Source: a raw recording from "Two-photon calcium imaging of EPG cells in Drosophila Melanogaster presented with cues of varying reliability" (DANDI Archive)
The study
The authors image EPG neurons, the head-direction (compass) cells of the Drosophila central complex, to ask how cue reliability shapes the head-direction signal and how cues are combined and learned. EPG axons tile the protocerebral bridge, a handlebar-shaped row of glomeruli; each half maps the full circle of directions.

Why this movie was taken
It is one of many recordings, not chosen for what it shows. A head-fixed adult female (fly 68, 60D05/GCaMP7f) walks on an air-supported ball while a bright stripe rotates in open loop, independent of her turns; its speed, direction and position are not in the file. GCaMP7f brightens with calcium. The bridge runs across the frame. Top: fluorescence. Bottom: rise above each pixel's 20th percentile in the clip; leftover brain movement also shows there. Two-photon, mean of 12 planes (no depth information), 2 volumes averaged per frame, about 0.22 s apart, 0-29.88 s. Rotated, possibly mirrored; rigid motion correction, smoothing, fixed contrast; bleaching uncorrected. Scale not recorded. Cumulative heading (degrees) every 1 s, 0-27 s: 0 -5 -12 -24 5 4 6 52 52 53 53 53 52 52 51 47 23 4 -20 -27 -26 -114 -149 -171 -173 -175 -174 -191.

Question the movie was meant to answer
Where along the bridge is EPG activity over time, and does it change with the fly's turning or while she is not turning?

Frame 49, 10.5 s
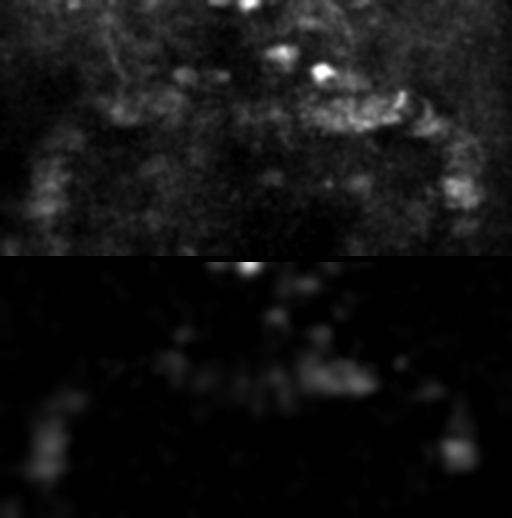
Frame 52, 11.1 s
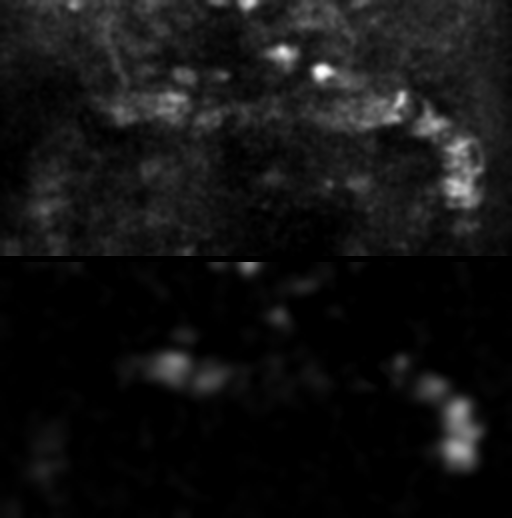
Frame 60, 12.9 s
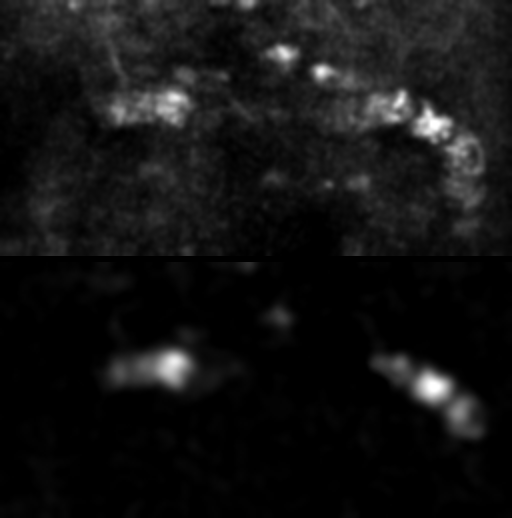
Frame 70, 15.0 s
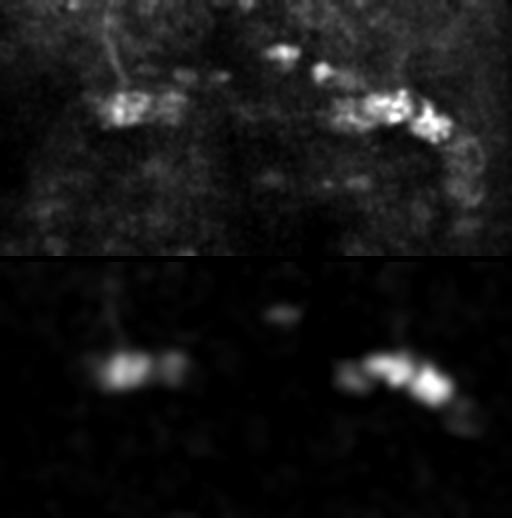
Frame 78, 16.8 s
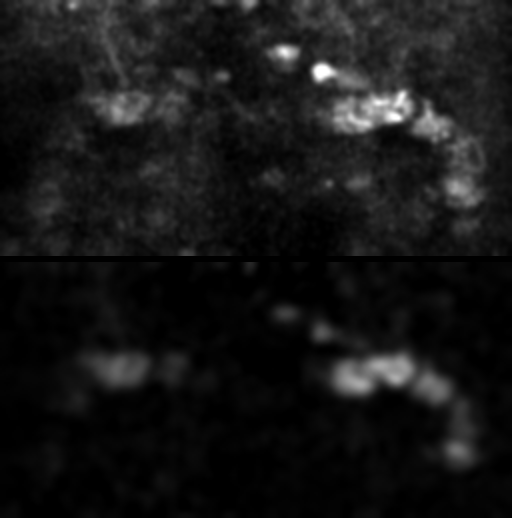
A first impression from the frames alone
Once per lap the EPG bump backs up and then relocates, at the same stage both times. Seen: after the narrow near-midline glomerulus and the opposite outer arm have been active, the bump steps back (from about 9.6 s and 20.9 s). It then cross-fades to the far lateral end and the opposite medial glomeruli (10.5-11.1 s and 22.7-23.1 s) without recruiting the glomeruli between in order. The fly stood still the first time and turned hard the second. Established: ring-neuron input can drag a bump or make it jump. Inference: the stripe may be hidden or poorly mapped at this stage. The bump would then relax toward a preferred network position and be recaptured when the cue returns. Holding still would be the simple expectation for a lost cue, so the backward step is the unexplained part.

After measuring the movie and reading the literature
Fly compass slips back, then catches the cue
As a bright stripe circled a fly, her compass activity followed it but, in both of the two passes recorded, slipped backwards at about the same point of the lap and then hopped to near where steady tracking would have put it; why is untested, because the stripe's position is not in the file.

The fly's compass is a bump of EPG activity that appears once in each half of the bridge. Here a stripe circles the fly regardless of her turns, and the bump circles at about 32 deg/s, near the 30 deg/s listed in the Methods. Outside the events her turning explains almost none of its movement, so the stripe is probably driving it.

In 2 of 2 passes, about 12 s apart, tracking fails. In the first the bump stalls, steps back 26 degrees with the fly still, then relocates. In the second it steps back 46 degrees during a 133-degree turn, then relocates. Individual glomeruli confirm the first retreat: those just passed brighten while the leading ones fade. Part of the apparent leap is anatomy, because the new sites neighbour the old ones on the ring. Fitting only earlier frames, the bump comes back to between 18 degrees behind and 27 ahead of its former line in lap 1, and 7-44 degrees behind in lap 2. An earlier, tighter figure was partly circular and is withdrawn.

The evidence against a fixed stage comes from this same fly. With two passes the stage effect is not significant (p = 0.24), and smaller back-steps are scattered round the lap (p = 0.81). Her reversed-stripe movie is also not significant (p = 0.15). Support comes from other flies: back-steps cluster at one stage in 3 of 4 other open-loop movies (flies 64, 63 and 30; p of 0.0035 or less), though fly 30 has only five. Retreat followed by cross-fade, as here, was identified only in fly 64, in 5 of 7 crossings.

The reading I favour, at 0.6, is partial loss of visual capture followed by recapture. What is seen is tracking, retreat and return near the line. The cause is untested, because stripe position is not in the file. A blind rear zone is not favoured: the panorama spans 360 degrees, and anatomy predicts full-field ER4d coverage. Uneven or immature ring-neuron weights are a comparable idea; the record gives the main fly's age as one day. Turning may have enlarged the second retreat, but the fastest turning moved the bump least, and it cannot explain the first. The backward step with the fly still rests on one event in this movie.

Plane averaging and 0.22-s frames limit the claim that intermediate glomeruli were skipped. The nearest paper opened is the source, whose Extended Data Fig. 7 I could not see; cue jumps resetting the bump are known. What is left as new is a backward slip within a lap of one steady stripe.

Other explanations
1. Self-motion integration. FOR: lap-2 retreat coincides with a -133 deg turn; the weak closed-loop correlation (+0.27) has the matching sign. AGAINST: lap 1 has no turn; outside the events zero-lag correlation is 0.00; within lap 2 the fastest turning (20-21 s, -81 deg) moved the bump only -8 deg and slower turning (21-22 s, -37 deg) moved it -23 deg, though calcium delay could shift this; in the fly 64 windows with known heading the turn was at most 18 deg. Contribution to lap 2: 0.4. Whole cause: 0.07.
2. Uneven ring-neuron weights giving preferred bump positions, with relaxation and then a switch. FOR: relocation without visible recruitment between; fly 63 bump nearly bimodal. AGAINST: within a movie it cannot be separated from a stripe-angle effect. 0.4, overlapping the main explanation.
3. Stripe truncated by the missing upper panel on the right, or occluded by nozzle or holder. FOR: missing panel documented. AGAINST: the lower row remains; angle unknown. 0.15.
4. Chance: a noisy bump whose two deepest slips fell one lap apart. FOR: p = 0.24 and 0.81 in this movie. AGAINST: clustering in 3 other flies. 0.15 for the "same stage" part in this fly.
5. Population-vector or wrap-around artefact. AGAINST: glomerular traces reverse locally. 0.05.
6. Motion or focus. AGAINST: shifts at most 0.4 px; both halves agree. 0.03.
7. Novel: active backward pull by the stripe's input. 0.15.

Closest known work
NEAREST OPENED: PMC12321575 (parts), same data type; open-loop stripe trials, and the bump shifting or not after a +/-120 deg cue shift. Left as new: a backward slip and relocation within a lap of one steadily rotating stripe. PMC5440168 (opened, passages): cites Seelig & Jayaraman 2015 and Kim et al. 2017 for cue jumps resetting the bump; its 240 deg display skipped the rear gap, unlike the 360 deg panorama here. PMC5328262 (opened, passages): plastic-weight model of landmark capture, 270 deg arena; predicts transitions between two stimuli, not a retreat with one. PMC11446847 (opened, passages): predicts that ER4d fields together cover the full visual field. PMC11349202 (opened, one passage): ring-neuron receptive fields framed in 270 deg. PMC12724720 (opened, keyword search, no match). PMC10354184, monarch compass and cue dynamics: not opened, search extract only. Seelig & Jayaraman 2015 could not be opened. The search was limited to openly licensed papers.

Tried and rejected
Motion, repeated frames and saturation. Self-motion as sole cause, lags -1 to +1 s and with the heading clock stretched: r between -0.19 and 0.15. Population-vector artefact. Rear display gap (360 deg panorama). My own claim that the bump returned to within about 10 deg of the line: withdrawn as partly circular and replaced by pre-event fits. My speed-against-stage test can be biased by the linear phase map, so it was replaced by clustering of small back-steps, with stage shuffled lap by lap. The first retreat detector misread jumps near 180 deg in fast movies, so its Rayleigh tests are not used. Closed-loop movie as a control: not usable.
DATA HANDLING: the 12-plane mean could hide an out-of-plane shift or mix planes, and cannot be excluded; both halves reversing together in order makes it unlikely. Two-volume averaging (0.22 s per frame) and GCaMP decay could make a fast sweep look like a cross-fade, so "without recruiting glomeruli between" means only at this resolution; they cannot by themselves make a bump step back for 1-2 s. The 30-s excerpt is the whole file, and is why only two passes exist. The lower panel's percentile baseline was not used for measurements.

